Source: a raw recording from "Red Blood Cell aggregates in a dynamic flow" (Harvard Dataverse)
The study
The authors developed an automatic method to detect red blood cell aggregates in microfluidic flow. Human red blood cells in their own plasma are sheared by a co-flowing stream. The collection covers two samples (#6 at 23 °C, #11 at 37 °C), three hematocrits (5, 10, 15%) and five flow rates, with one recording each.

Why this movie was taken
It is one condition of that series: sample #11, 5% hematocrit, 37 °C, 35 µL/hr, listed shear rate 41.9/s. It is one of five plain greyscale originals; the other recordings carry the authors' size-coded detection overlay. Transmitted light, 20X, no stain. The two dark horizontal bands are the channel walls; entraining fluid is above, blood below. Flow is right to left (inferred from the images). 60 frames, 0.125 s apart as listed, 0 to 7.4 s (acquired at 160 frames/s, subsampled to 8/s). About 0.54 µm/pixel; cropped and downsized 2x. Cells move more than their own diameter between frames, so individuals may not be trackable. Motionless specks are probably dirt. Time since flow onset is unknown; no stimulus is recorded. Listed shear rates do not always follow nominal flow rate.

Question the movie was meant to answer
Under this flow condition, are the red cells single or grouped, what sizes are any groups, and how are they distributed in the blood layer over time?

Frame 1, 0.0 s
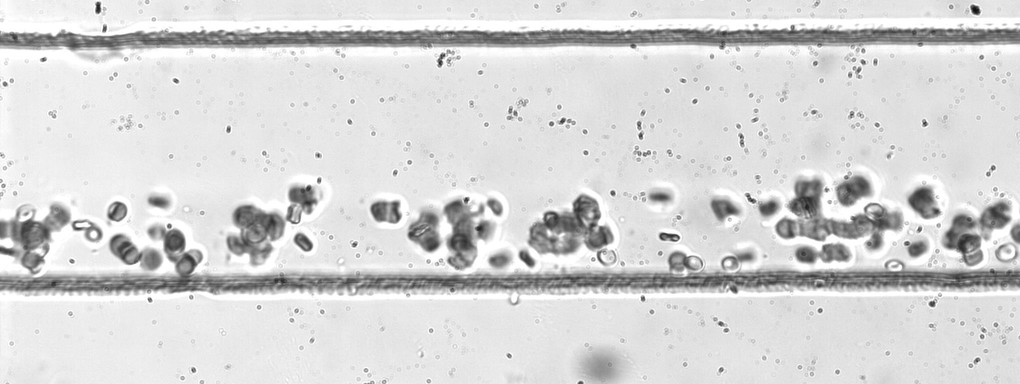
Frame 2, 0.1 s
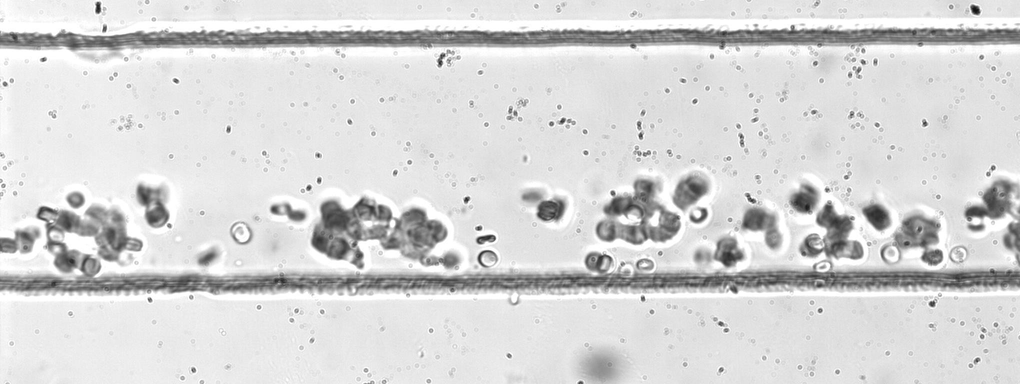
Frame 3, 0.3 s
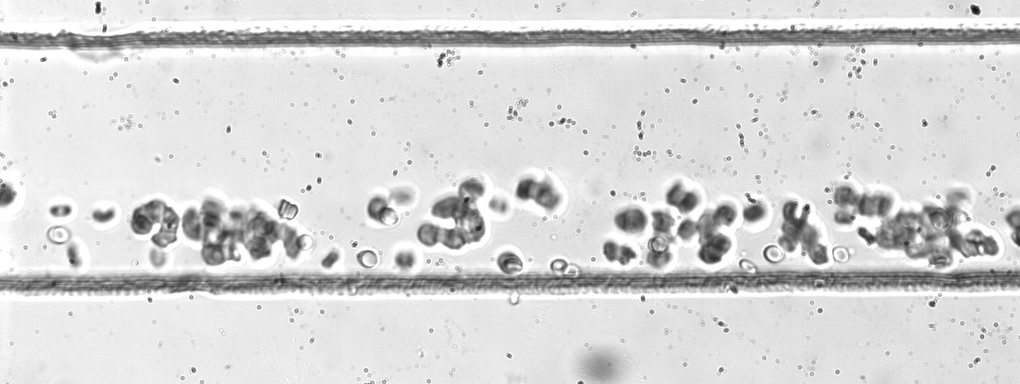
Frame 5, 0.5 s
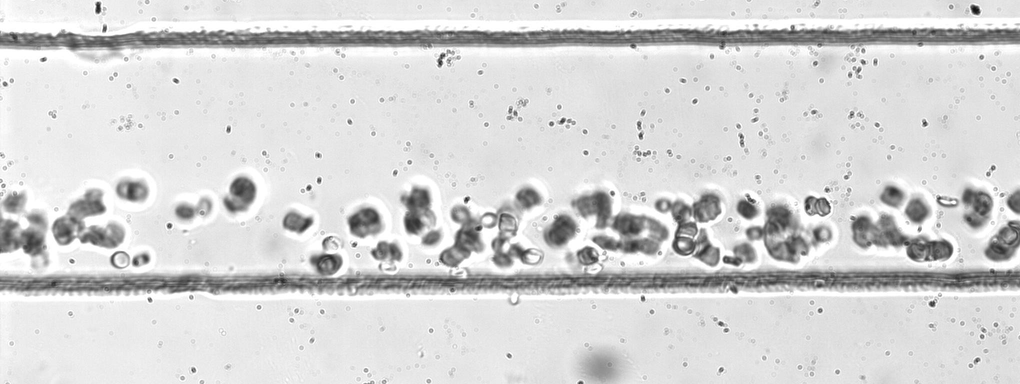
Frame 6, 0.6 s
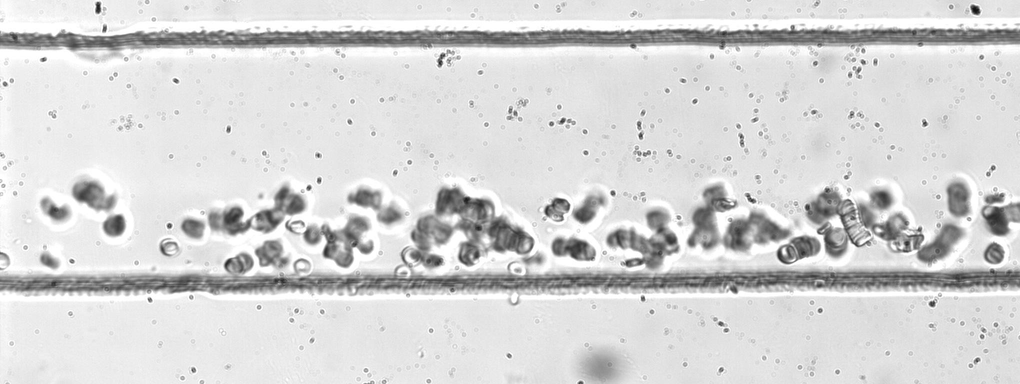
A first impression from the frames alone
Large clumps tend to be blurred and slow; sharply focused objects tend to be single cells and short, fast rouleaux. The frames repeatedly show broad irregular clumps out of focus, while crisp objects are mostly single discs or stacks of a few cells. The notes give tracked sharp stacks about 105-142 µm per 0.125 s and several blurred groups 30-90 µm, though heights also differ. Faster settling of aggregates than of single cells is established knowledge. Inference: large groups may be concentrated near the channel floor, so size could be sorted by depth as well as by height. A size count at one focal plane would then mix cells exposed to different shear. Blur also hides gaps and can make clumps look larger, so the association may be partly optical.

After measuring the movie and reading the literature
Blurred red cells flow slower; size matters little
In five recordings of one blood sample filmed at one focal plane, out-of-focus red cells and groups on average moved slower than sharp ones at a similar distance from the side wall, as depth in the flow would predict, while bigger clumps were not shown to sit in a separate slower layer.

Depth was never measured in these recordings, and no focal series or inverted channel exists, so whether clumps sink cannot be settled. What can be asked is whether blur, size and speed go together at the same distance from the side wall.

Blur and speed do, on average. In the named movie single objects cannot be followed: matches between consecutive frames score no better than between unrelated ones. Averaging over classes works. After blurring every image to lessen a matching bias, sharp objects were faster by centroid in 15 of 15 height bands across five movies, with the 95% interval above zero in 11, including 2 of 3 in the named movie. By peak position it was 13 of 15; the top bands of Q20 and Q7.5 went the other way.

The simplest reading is the flow profile. The sister paper gives a 60 µm deep channel and 4 µm depth of field. Flow is slower towards floor and ceiling, where objects would be out of focus if focus is near mid-depth, which is assumed. Blurred single-like cells are slower too in 3 of 3 movies with usable tracking (partial rho 0.38 to 0.48), so clump size is not needed there. In the named movie that single-cell test is inconclusive, 0 of 3 bands, one with the opposite sign. Tracked groups above 700 px² show the relation clearly in only 1 of 3 movies, from 23 objects.

Size is the weak part. In the named movie 38% of 247 single-like objects are blurred against 62 to 72% of larger ones. No overall trend appears in the other four, although the quarter of objects nearest the side wall leans the reader's way in all five. Tracked objects suggest larger is slower (partial rho -0.21 to -0.35), but large ones are seldom accepted. Comparing objects of similar focus, small ones were clearly faster in 0 of 15 bands and large ones in 4.

The raw data could produce part of the appearance. Each frame projects many depths: randomly placed small objects put 30% of covered area in large components against 48% observed, so grouping is real but its measured size is inflated. Class averaging hides individual speeds, and 8 frames per second prevents tracking in fast flow.

PMC6053157, the nearest paper opened, already warns that aggregates in different planes overlap and alter measured size. What remains is a measured blur-speed association in one blood sample: an ordinary depth effect most likely, and a caution for one-plane sizing. The linked Physiol Meas article was not available to read.

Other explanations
1. Large aggregates settle, so they are blurred and slow (the reader's reading; about 20% as a real secondary contribution). Decisive tests (focal series, inverted channel, density-matched plasma) cannot be run.
For: Q35 blurred fraction rises from singles to stacks; near-wall size-blur rho negative in 5 of 5 movies; tracked speed-area partial rho -0.35, -0.21, -0.26; sampled Q35 blurred objects mostly look dark with a bright halo.
Against: no overall size-blur trend in 4 of 4 slower flows; tracking accepts only 0-6% of objects >1500 px²; with similar focus, small objects are clearly faster in 0 of 15 bands and large ones faster in 4 of 15.

2. Blur and overlap inflate size (likely partial, about 60%). For: random pasting of objects <900 px² puts 30% of covered area in components >1800 px² in Q35, against 48% observed (36 vs 60% Q20, 18 vs 43% Q10). Gaussian blur enlarges single cells only 4-27%. Against: the excess means grouping or patchy feeding beyond chance.

3. Distance from the side wall alone. Not supported: effect remains within bands and with height regressed out.

4. Matching artefact (sharp and blurred images correlate differently). Reduced, not fully removed, by blurring all images first: sign kept in 15 of 15 bands by centroid.

5. Motion blur. Unlikely: the fast objects are the sharp ones.

6. Clumps lag because they span a shear gradient. Not separable here; cannot explain the effect in tracked singles.

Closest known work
Nearest: PMC6053157 (opened, passages). Same: set-up, flow rates, sample #11, awareness that different planes overlap in a 60 µm channel with 4 µm depth of field. Different: no blur-speed relation in the passages read. Left as new: only the measured blur-speed association in these five recordings.
PMC5355999 (opened, passages): 40 µm deep bifurcation, focus covers whole depth, overlapped cells noted, inlet stirred against sedimentation; no focus-speed measurement in passages read.
PMC9670059 (opened, passages): aggregates sedimenting in dextran, terminal velocity modelled as rising with radius squared, largest leaving the view fastest; not a channel flow.
PMC4065105 (abstract only): infers three-dimensional velocity and haematocrit from images in bifurcating channels.

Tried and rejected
Per-object tracking in Q35 and Q20: not usable, real scores equal null scores.
Interior Laplacian sharpness: replaced by boundary sharpness, which depends less on internal structure.
Static specks as floor or ceiling marker: not used; their depth is unknown and several marks keep their image position in all movies while the walls shift (a check images).
Defocus sign as depth side: dark-centre and bright-centre blurred singles have overlapping speeds, so no side was assigned.
Tracked size-speed correlation as proof of sorting: rejected, because large objects are rarely accepted and the equal-focus ensemble test does not reproduce it.
Searches for focus-speed or depth-sorting reports: no direct match found.

